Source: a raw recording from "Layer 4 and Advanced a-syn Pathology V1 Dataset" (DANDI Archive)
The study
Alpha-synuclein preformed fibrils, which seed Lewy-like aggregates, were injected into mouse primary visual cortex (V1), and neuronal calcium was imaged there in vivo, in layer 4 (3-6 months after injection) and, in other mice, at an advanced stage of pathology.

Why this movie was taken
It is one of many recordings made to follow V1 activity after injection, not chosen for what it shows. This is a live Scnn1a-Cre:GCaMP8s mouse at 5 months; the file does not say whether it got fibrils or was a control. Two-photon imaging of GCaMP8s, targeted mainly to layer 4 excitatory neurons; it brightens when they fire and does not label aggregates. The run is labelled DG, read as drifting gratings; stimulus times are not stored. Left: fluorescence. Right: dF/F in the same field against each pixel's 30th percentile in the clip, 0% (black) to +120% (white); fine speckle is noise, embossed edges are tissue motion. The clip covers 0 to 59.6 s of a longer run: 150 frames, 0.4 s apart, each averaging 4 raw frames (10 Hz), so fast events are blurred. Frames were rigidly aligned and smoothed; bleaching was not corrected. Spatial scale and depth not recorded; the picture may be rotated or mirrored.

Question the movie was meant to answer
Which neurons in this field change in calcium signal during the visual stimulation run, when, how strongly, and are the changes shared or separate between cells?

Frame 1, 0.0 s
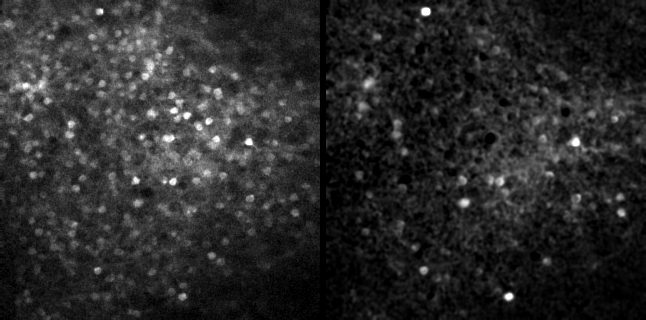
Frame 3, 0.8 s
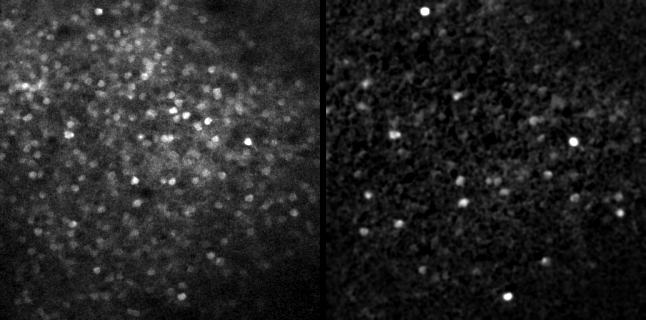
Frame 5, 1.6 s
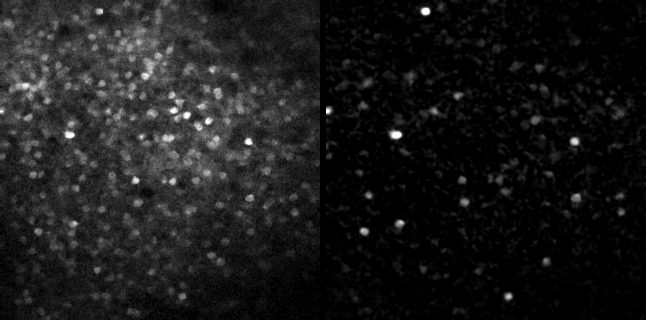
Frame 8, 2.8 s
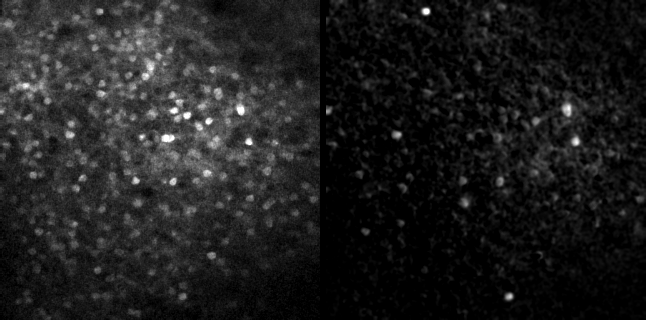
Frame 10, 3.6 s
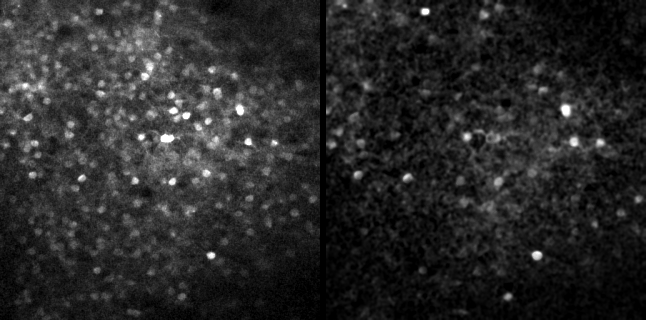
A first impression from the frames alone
The active set at the end of the clip may replay the set from 48 s earlier. Seen: the 47.6 s frame again shows several responders of 0.0 s: the right-hand neuron, two cells left of the diffuse patch, a lower right cell, the bottom cell, and the same band of raised neuropil. The 59.6 s frame shares with 11.6 s the right-edge neuron, two lower right cells, the lowest bright right-hand cell, a central pair member and the upper right-hand neuron. 56.0 s shares several cells with 8.4 s. Inference: 48 s is twelve periods of the 4 s beat, which would fit a fixed sequence of twelve conditions starting again, so tuning order could be recovered without stimulus times. Against it: the topmost neuron (0 s) and the upper left neuron (47.6 s) do not match, some shared cells are active for long stretches, and the match was made by eye with only about 12 s of overlap.

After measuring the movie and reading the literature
No clear sequence replay 48 seconds later
Many nerve cells in this patch of mouse visual cortex pulse about every four seconds, and although some cells active early are active again at the end, a 48-second repeat is not distinguishable from overlap at other gaps such as 52 seconds.

The tests needed to support a 48 s cycle are three: that 48 s beats other multiples of 4 s, that it repeats later in the run, and that it appears in other runs. The first came out against the claim or tied, the second cannot be run because only 60 s of the run is available, and the third gave 0 of 5 movies.

A fixed order of grating conditions would make the same tuned cells return after one full cycle. The reader proposed 48 s from cells seen at 0 and 47.6 s, 8.4 and 56.0 s, and 11.6 and 59.6 s. I segmented 251 cells and subtracted neuropil. The overlaps are real: 14 shared cells against 6.5 expected at 0 and 47.6 s, 10 against 2.8 at 11.6 and 59.6 s. Some numbers favour the reader. Frame 142 is the best of 60 late frames for frame 22, and thresholded overlap is higher at 48 s than at 40 or 44 s (0.169, 0.094, 0.122).

But 52 s gives the same overlap, 0.165. High-passed similarity at 40, 44, 48 and 52 s is equal within 0.02. With each cell's 4 s response also removed, 48 s is -0.043 against a mean of -0.069 over all pairs, p 0.19 from only three trial pairs. In the right half, where the reader placed the effect, 48 s shows no excess (-0.057). A planted repeat of 20% strength with dropout and random gains was detected in 60 of 60 runs. The reader's refutation rule is met for 52 s, though in the thresholded and unfiltered measures not for 40 and 44 s.

The better account is a 4 s rhythm in 156 of 251 cells over cell sets that persist many seconds, part of which is up again in the last 20 s. The bottom and right-edge cells are each active 41% of the clip. The cause of the rhythm and of the slow return is untested, because neither stimulus times nor behaviour is stored.

The raw handling could contribute. Averaging four raw frames blurs onsets, and the 60 s excerpt leaves three trials at this lag. Each pixel's baseline comes from the clip, though I used the fluorescence panel. In-plane motion is small and does not repeat at 48 s, but image sharpness follows the beat and correlates at 40-52 s, so a focus contribution is not excluded. Saturation is not the cause.

The record gives no stimulus order and no source paper was found. Recurring V1 ensembles scored by frame similarity are established (PMC8376248); nothing new remains.

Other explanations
(1) Fixed sequence of twelve 4 s conditions. For: above-chance shared cells, frame 142 the best late match to frame 22, Jaccard at 48 s above 40 and 44 s. Against: tied with 52 s; p = 0.19 over 3 block pairs; right half, where the reader placed it, gives no excess; 0 of 5 other movies. About 5%. 
(2) Randomised conditions with some trials sharing a condition. For: isolated similar block pairs, e.g. 2 and 5 at 0.08. Against: those lie close in time. Not testable without stimulus times. About 40% as an added ingredient, compatible with the best explanation. 
(3) Slow state (running, pupil). For: block-like states. Not testable, no behaviour. About 40% as an added ingredient. 
(4) Focus or tissue shift. In-plane residual shift is small (mean 0.29, max 0.57 px) and does not repeat at 48 s (y 0.03, x 0.02). But a sharpness measure does correlate at 40-52 s (0.47, 0.60, 0.37, 0.84) and carries 4 s power (0.22). Activity itself changes sharpness, so this does not separate focus from firing. Lowest of those four at 48 s. About 15% as a contributor. 
(5) Display saturation. Dropping 28 near-saturated cells leaves 48 s at -0.057, with no excess; not the cause.

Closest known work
PMC8376248 (opened by keyword passages), the nearest: mouse V1 layer 2/3, Jaccard similarity between frame vectors to find recurring ensembles under drifting gratings and at rest. Same: recurring sets of co-active V1 cells scored by frame similarity. Differs: one orientation, known times, layer 2/3, no fibrils, no recovery of a hidden sequence. Nothing is left as new here. 
PMC7092962 (opened by keyword passages): V1 responses to oriented gratings by depth; deep neurons have high baseline responses at all orientations, which would fit a shared 4 s response. Differs: known stimuli, no replay question. 
PMC8643497 (opened by keyword passages): striatal alpha-synuclein fibrils, layer 2/3 somatosensory cortex, raised activity and synchrony. Differs: region, no gratings, no sequence. 
PMC11785254 (opened by keyword passages): fibril model, cortical hyperexcitability; no grating passage matched. 
PMC8397766 (abstract only): V1 grating responses stable across weeks; no hidden-sequence test.

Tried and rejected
Onset-only vectors: 12-trial lag -0.040, p 0.31; start phases -0.088 to +0.029. These drop the event under way at 0 s, so were not used for the verdict. 
The circular-shift null of a check gave positive z at many lags and was not used. 
High-passed matched rows 0-28: 28 s 0.106 against 48 s 0.083; right half 40 s 0.113, 44 s 0.088, 48 s 0.051. 
The first planted control (10% gives +0.08) copied noise along with signal, so it overstates sensitivity; replaced in a check. 
In my first draft I counted negative block pairs as evidence against; wrong, since the mean of all pairs is -0.069. 
Field matching with two other recordings of mouse 1155 found none (best 0.08), with no positive control. 
'Central' cell 5 was saturated and ignored. 
A 32 s peak in rec_16238958 (0.032) and a 52 s peak in rec_16239385 (0.067) have p below 0.001 uncorrected: at different lags, so no common order; whether they mark real within-run repeats is untested.

